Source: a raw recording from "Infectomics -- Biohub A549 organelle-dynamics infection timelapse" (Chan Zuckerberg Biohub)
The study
Live human A549 lung adenocarcinoma cells carrying fluorescent reporters are filmed on Mantis, a combined label-free and light-sheet microscope, with or without virus. With this marker the archive lists 30 dengue fields and 6 uninfected control fields.

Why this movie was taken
It is one of many fields recorded to follow organelles during infection; nobody chose it for what it shows, and it may be uneventful. It is labelled dengue virus, MOI 5. Left panel: fluorescence, green = SEC61B (endoplasmic reticulum), magenta = pAL40 (viral infection reporter). From general knowledge, not the record, such flavivirus sensors are anchored in the endoplasmic reticulum and move into the nucleus once the viral protease cuts them. Right panel: label-free phase of the same field, one plane only. 67 frames, 30 min apart, from 3 h to 36 h after infection (taking the archive's 'hours post perturbation' as the first frame); 0.227 µm per pixel. Fluorescence is a projection that may not span the whole cell depth, shown with fixed contrast and gamma 0.7; the brightest parts can saturate. Bleaching, drift and focus are uncorrected.

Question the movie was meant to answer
Do the endoplasmic reticulum marker, the infection reporter and the cells' appearance change over these hours, and if so when and in which cells?

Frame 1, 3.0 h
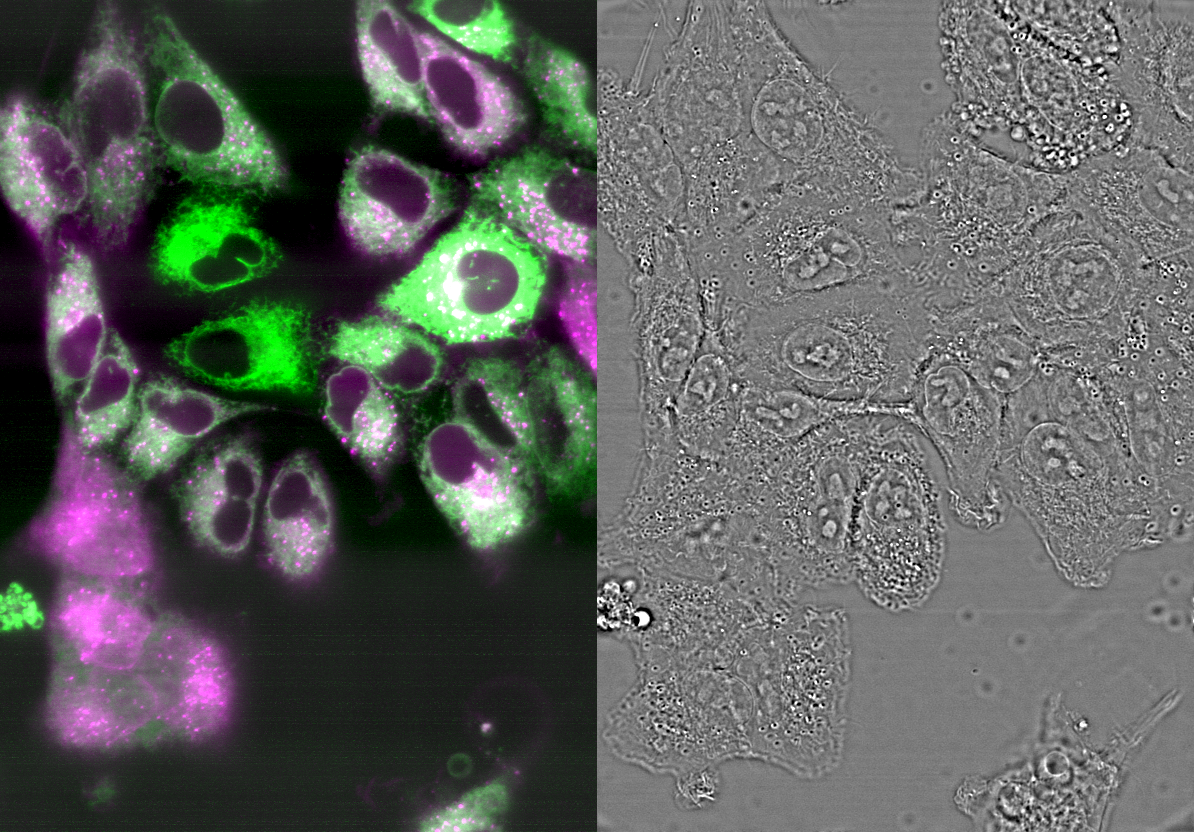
These A549 lung epithelial cells carry two readouts on the same organelle. SEC61B, a subunit of the ER translocon, outlines the endoplasmic reticulum: a dense perinuclear mass that thins into peripheral tubules and runs into the nuclear envelope. In a few cells it also forms lines crossing the nucleus, probably envelope infoldings. Dengue depends on this membrane, since in other work its polyprotein is translated into the ER and its replication compartments bud into the ER lumen. pAL40 should report that step: viral protease would cut the ER-anchored sensor and free it to enter the nucleus.

At 3 h most cells look uncut. pAL40 overlaps SEC61B around the nucleus and gathers in cytoplasmic puncta, perhaps lysosomes or sensor aggregates, while nuclei stay darker than cytoplasm. Their faint nuclear haze varies between cells and could be leak or out-of-focus light, so it sets the baseline. That fits an early stage, when little protease would be expected.

Expression is uneven. Two cells rich in SEC61B show almost no pAL40 and could not report infection; a cluster at the sheet's lower edge has pAL40 but little SEC61B. Phase shows mostly flat, spread cells with distinct nucleoli, though a vesicle-laden pair and some debris show that not every cell began healthy.

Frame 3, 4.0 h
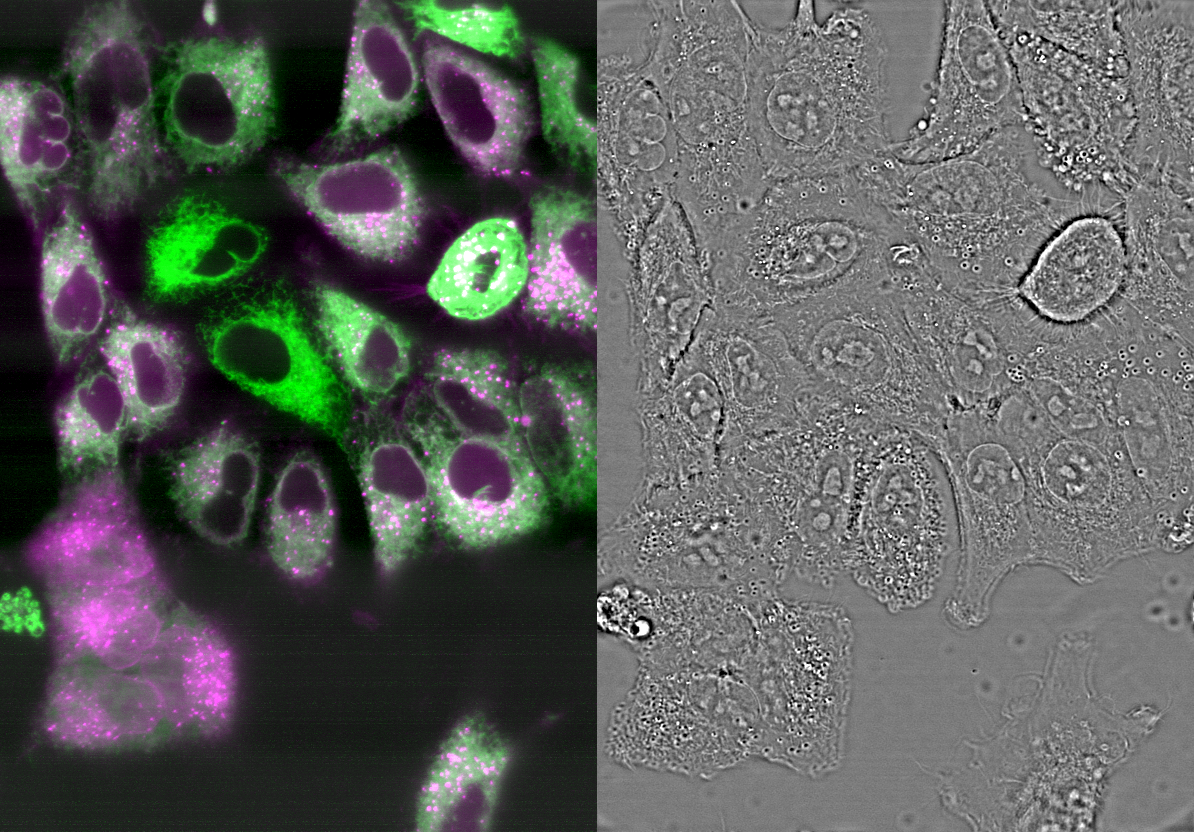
One cell, the brightest for SEC61B, appears to have entered mitosis. At 3.5 h it was still spread, with an intact nuclear outline crossed by ER-marked lines. By 4.0 h it has rounded up, leaving thin retraction fibres on the substrate, and its ER surrounds a narrow, bar-shaped region that excludes SEC61B. That bar is probably the aligned chromosomes, with the nuclear envelope dispersed into the ER, although no DNA marker confirms it. The lines may have been envelope folds deepening before breakdown, but a neighbour keeps a similar fold without rounding, so folds alone do not predict division.

This matters for reading pAL40, because open mitosis removes the barrier the sensor depends on. Nuclear signal in the daughters just after division would not by itself indicate protease activity.

Elsewhere, pAL40 remains perinuclear and in puncta, with nuclei still near baseline, so no cell shows convincing cleavage yet. Neighbours crawl and reshape, and the lone cell beyond the sheet moves further into view, as motile epithelial cells do.

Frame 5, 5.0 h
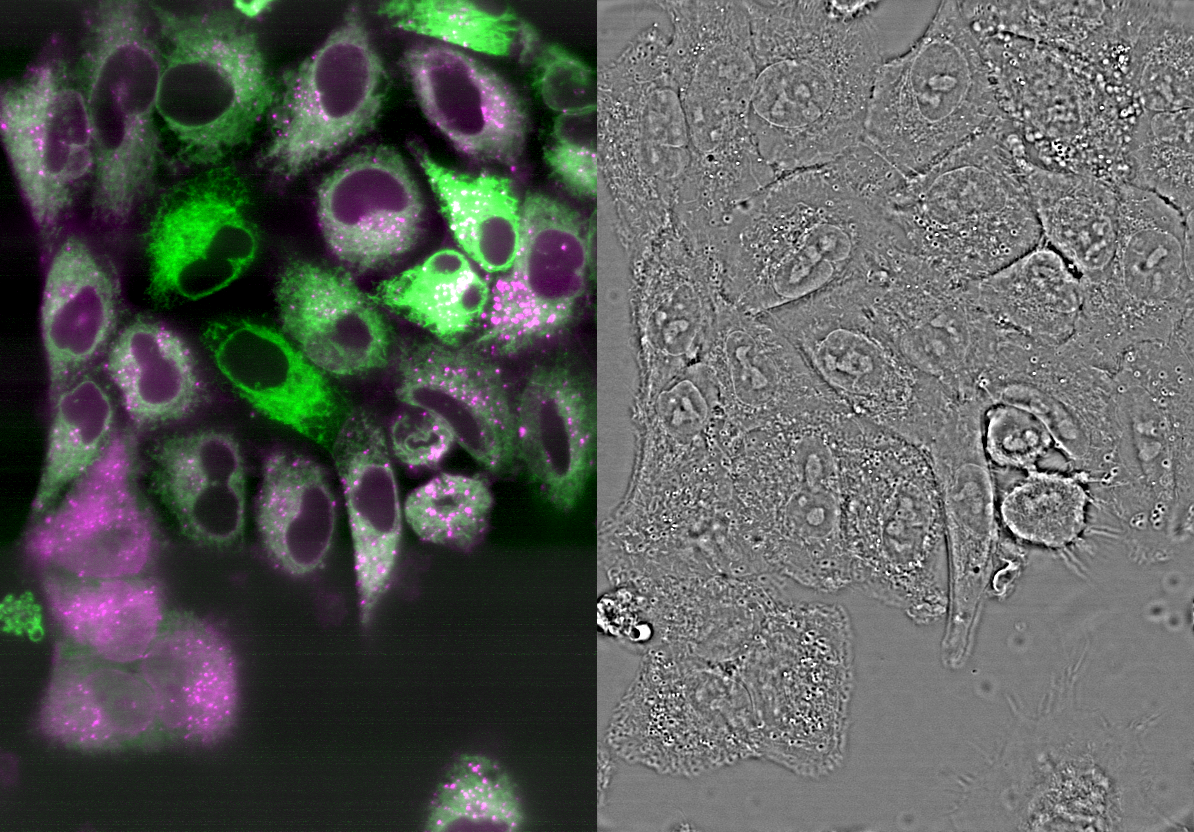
The SEC61B-bright cell has completed mitosis, which supports reading its dark bar as chromosomes. Two daughters are present by 4.5 h, and by 5.0 h they have respread and SEC61B rims their nuclei, so the ER has rebuilt the envelopes. One daughter shows two SEC61B-free compartments, perhaps a lobed nucleus or missegregated chromosomes. Both inherited puncta, yet neither nucleus is enriched in pAL40. Passage through open mitosis therefore did not load these nuclei with sensor, as expected if most of it remains uncut and membrane-bound.

A second cell, near the sheet's lower edge, follows. Its folded nucleus was intact at 4.0 h; by 4.5 h SEC61B membrane surrounded irregular dark patches, consistent with envelope breakdown. At 5.0 h two rounded cells occupy its place, probably daughters just separated. Another folded nucleus still has not divided, so folds remain a weak predictor.

Other nuclei stay near baseline, giving no convincing cleavage. Cell division, not infection, dominates this interval.

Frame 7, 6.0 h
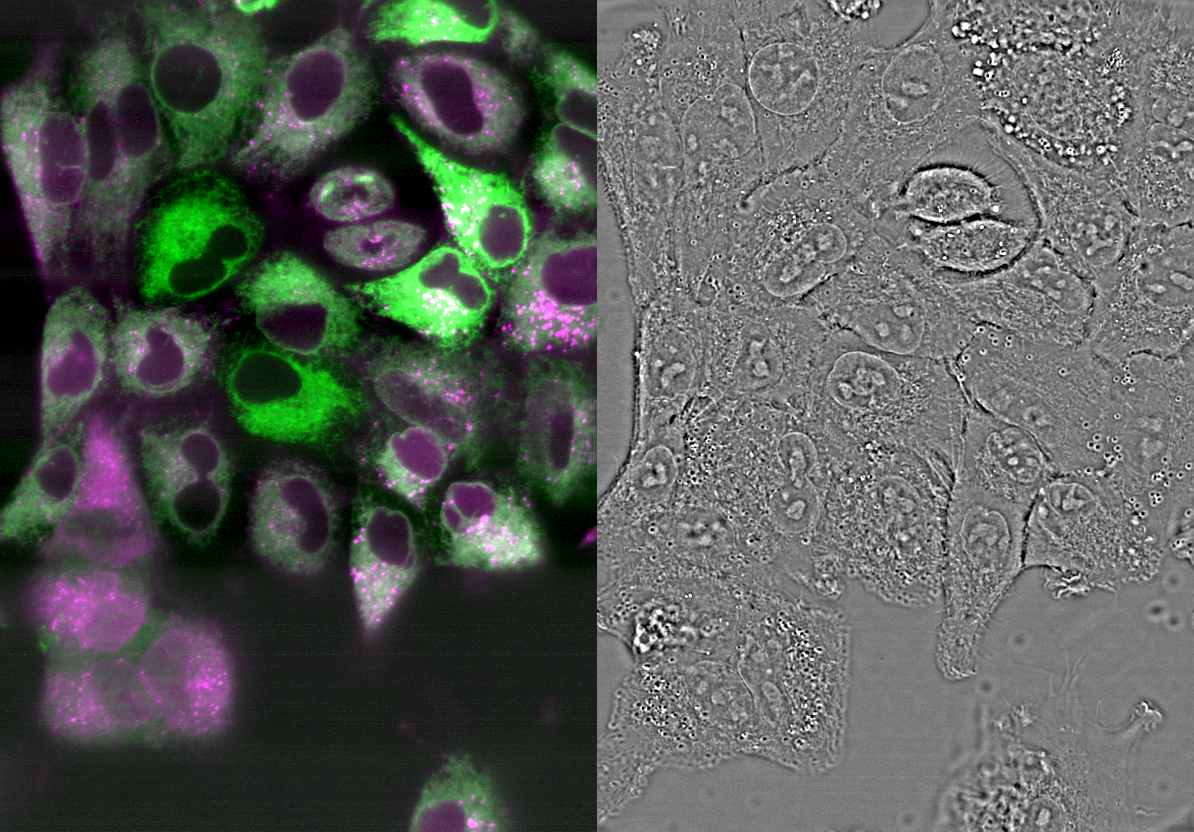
A third cell, in the upper middle of the sheet, has divided. It had an intact crescent nucleus at 5.0 h. By 5.5 h it had rounded, with ER around irregular dark patches, and by 6.0 h two daughters lie side by side, still compact. SEC61B forms dense bars in one of them, probably stacked ER sheets not yet respread.

The second dividing pair rebuilt SEC61B-rimmed nuclei by 5.5 h and has flattened since. Both nuclei carry more pAL40 haze than most neighbours, perhaps sensor trapped as the envelopes closed, or light from above and below in thick cells. This tempers my earlier claim that mitosis does not load nuclei; persistence after spreading would be needed to suggest cleavage. One nucleus is lobed, with a small separate compartment.

The SEC61B-bright daughter's two compartments now look joined, favouring a lobed nucleus over missegregation. Interphase nuclei remain near baseline. In phase, vesicles look more prominent in the already unhealthy pair, which is not attributable to virus.

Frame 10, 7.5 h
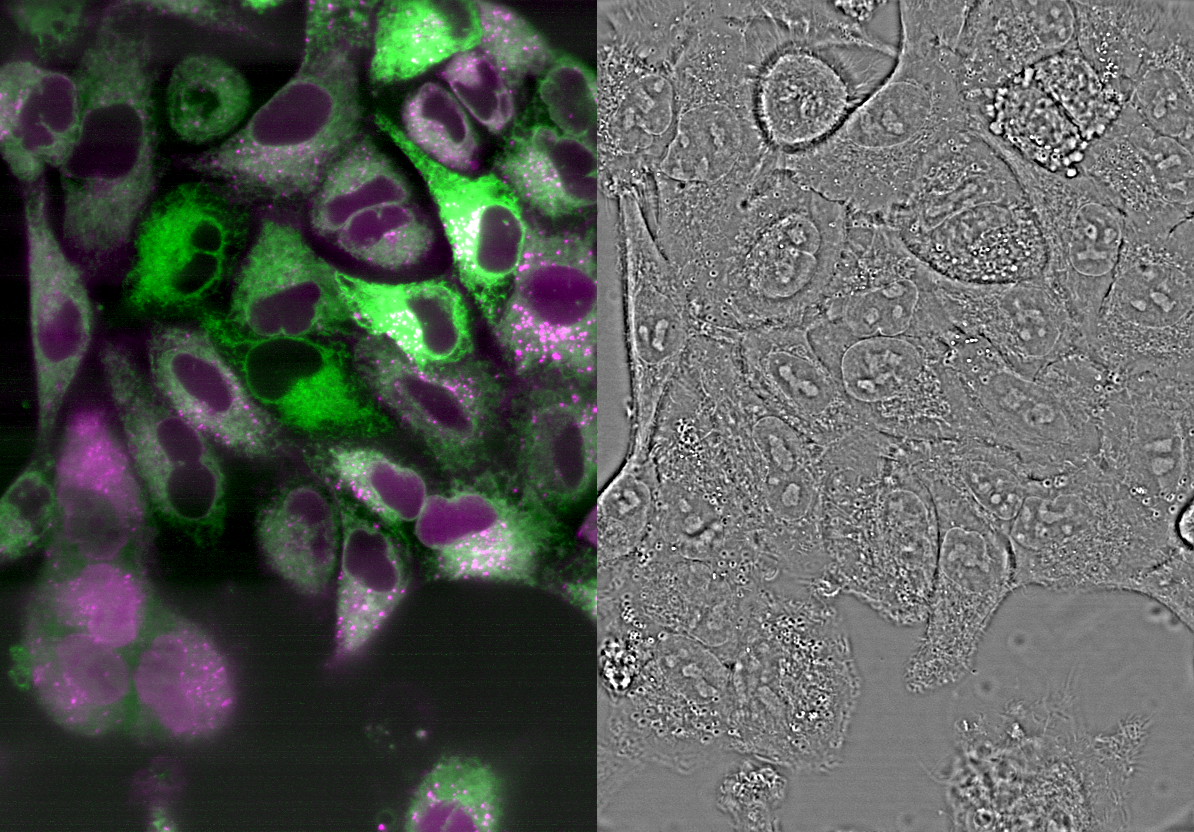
Cell division still dominates, but two nuclei now deserve watching as possible reporters of infection. The pair from the second division have spread, yet pAL40 still fills both nuclei; after 6.5 h it strengthens in the outer sister and holds level in the other. That meets the persistence test I set, although fill in both sisters also suits sensor shared and trapped at mitosis. Continued nuclear gain with cytoplasmic loss would favour protease cleavage. The lower cluster may be moving that way: pAL40 falls in its cytoplasm while its round nuclei stand out, although out-of-focus light limits that reading.

The third pair regained SEC61B-rimmed nuclei by 6.5 h and lost its dense ER bars while flattening, supporting temporary ER stacking. A fourth cell, near the top, rounded at 6.5 h, was two blebbing cells at 7.0 h and had rimmed nuclei by 7.5 h. It was vesicle-laden beforehand, so vesicles alone do not mark a dying cell, as I implied. Another upper cell has now rounded, SEC61B surrounding an irregular dark ring, probably prometaphase chromosomes.

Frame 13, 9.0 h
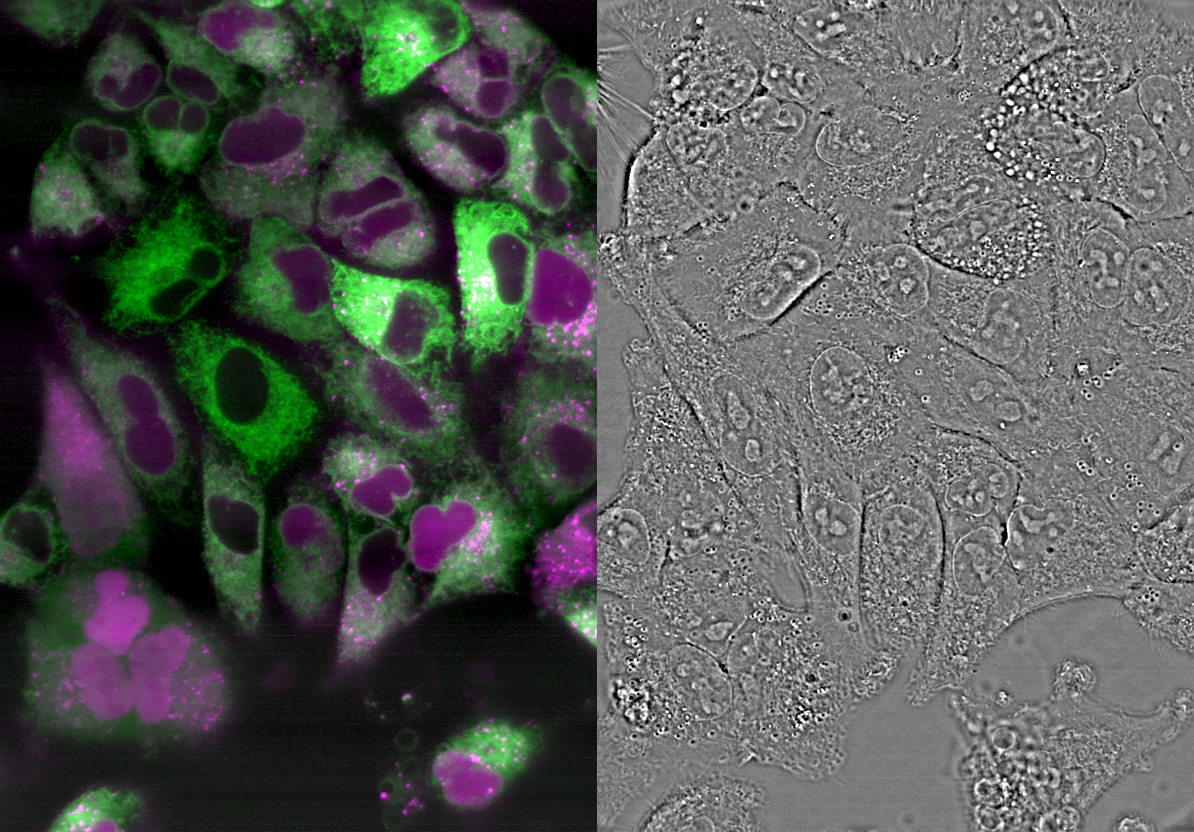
Protease cleavage is now the best explanation for pAL40 entering nuclei in a subset of cells. One sister from the second division gains about half as much nuclear signal again between 7.5 and 9.0 h, long after its envelope re-formed, so trapping at mitosis no longer explains it well; the other stays level and may hold only trapped sensor. The lower cluster shows the swap expected of cleavage, its cytoplasmic pAL40 roughly halving while its nuclei brighten past it. A nearby cell at the sheet's lower edge also brightens in its nucleus from 8.0 h, and a puncta-laden cell at the right edge gains more, neither with a visible division. The lone cell beyond the sheet rounds at 8.0 h, and by 9.0 h a spread cell with a pAL40-filled nucleus lies there, probably a daughter. Sensor leak remains possible, and some uncut sensor clearly stays in cytoplasmic puncta.

Several neighbours rich in SEC61B and pAL40 keep dark nuclei, so conversion is cell by cell, as expected if infection is asynchronous. Their ER and phase appearance show no consistent damage. The rounded upper cell has divided, its daughters' nuclei rimmed by 8.5 h.

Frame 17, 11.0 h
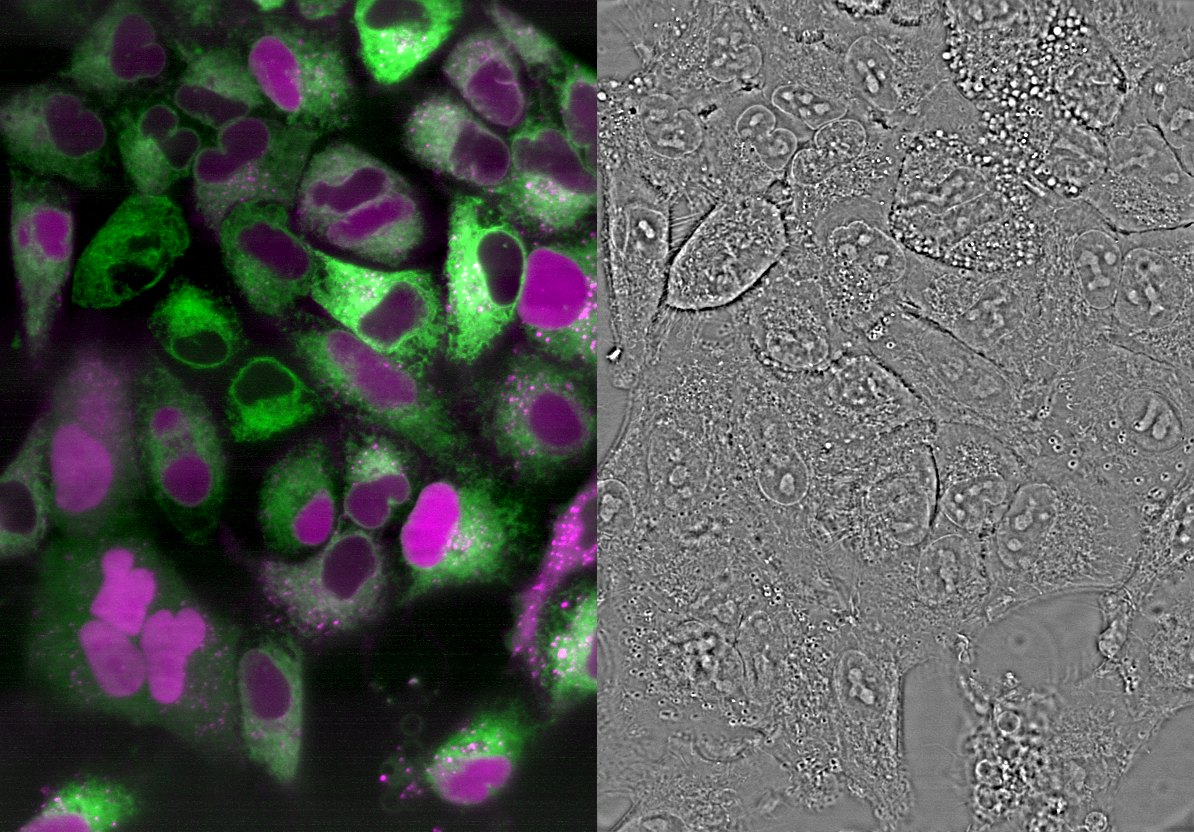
Nuclear sensor release is spreading: about half the nuclei now hold more pAL40 than the cytoplasm around them, most only weakly and partly because that cytoplasm is dimming. The sisters from the second division differ. One sister's nucleus roughly doubles in pAL40 from 9.0 h to become the brightest in the sheet, while the other's stays near its earlier level and may hold mostly trapped or leaked sensor. In the small cell beside them, pAL40 rises in the nucleus as the cytoplasm becomes more SEC61B-dominated, the shift from ER to nucleus expected of protease cleavage. An upper cell's nucleus brightens from about 10.0 h and a left-edge cell's also gains. The other nuclei stay darker than their cytoplasm, and the converting cells retain a continuous ER without visible damage.

Division continues alongside. A SEC61B-rich, pAL40-poor cell rounds by 10.0 h, forms two daughters by 10.5 h, and has rebuilt ER-rimmed nuclei by 11.0 h. They stay dark, but with so little sensor that says nothing about infection. Its SEC61B-rich neighbour is now rounding, its nuclear outline broken into irregular patches, probably entering mitosis.

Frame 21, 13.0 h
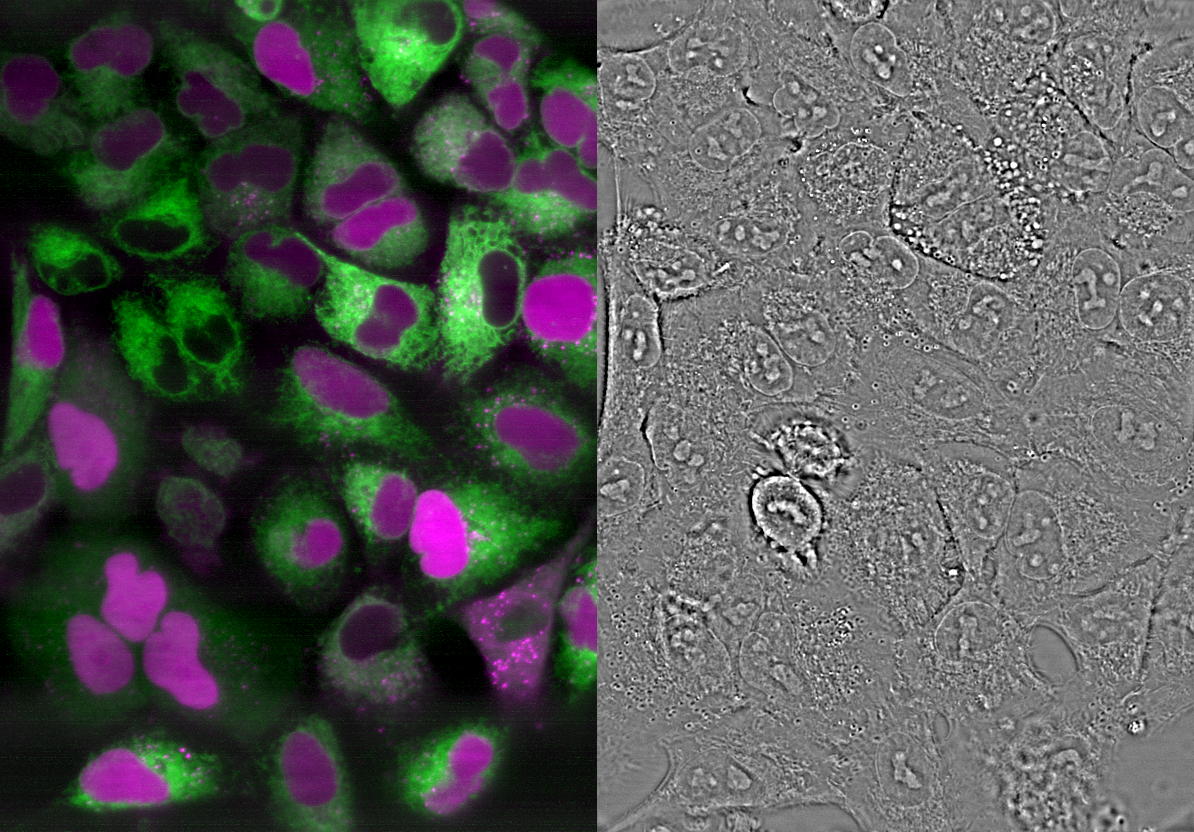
Nuclear sensor release is broadening rather than only deepening in cells already converted: about two-thirds to three-quarters of measurable nuclei now hold more pAL40 than their cytoplasm, up from about half at 10.5 h. The brightest nucleus gains further and nears the display limit. The third division's daughters, still pressed together and full of vesicles, convert unequally: one nucleus brightens clearly between 11.5 and 12.5 h while its sister's hardly changes, as expected if each cell cuts its own sensor. The small cell beside the brightest one does not clearly gain more. Conversely, a cell at the right edge spreads to reveal abundant pAL40 and many puncta around a dark nucleus, so plentiful sensor alone does not load a nucleus. That supports cleavage over simple leak, though cells may differ in leakiness.

The rounding SEC61B-rich cell did divide: two daughters at 11.5 h had ER-rimmed nuclei by 12.0 h. A different cell, with one large and one small nuclear compartment, contracted from about 12.0 h and became two rough, refractile bodies by 13.0 h, with pAL40 no longer nuclear. This could be a fast division or fragmentation in death; respreading would decide. Elsewhere the ER network remains continuous.

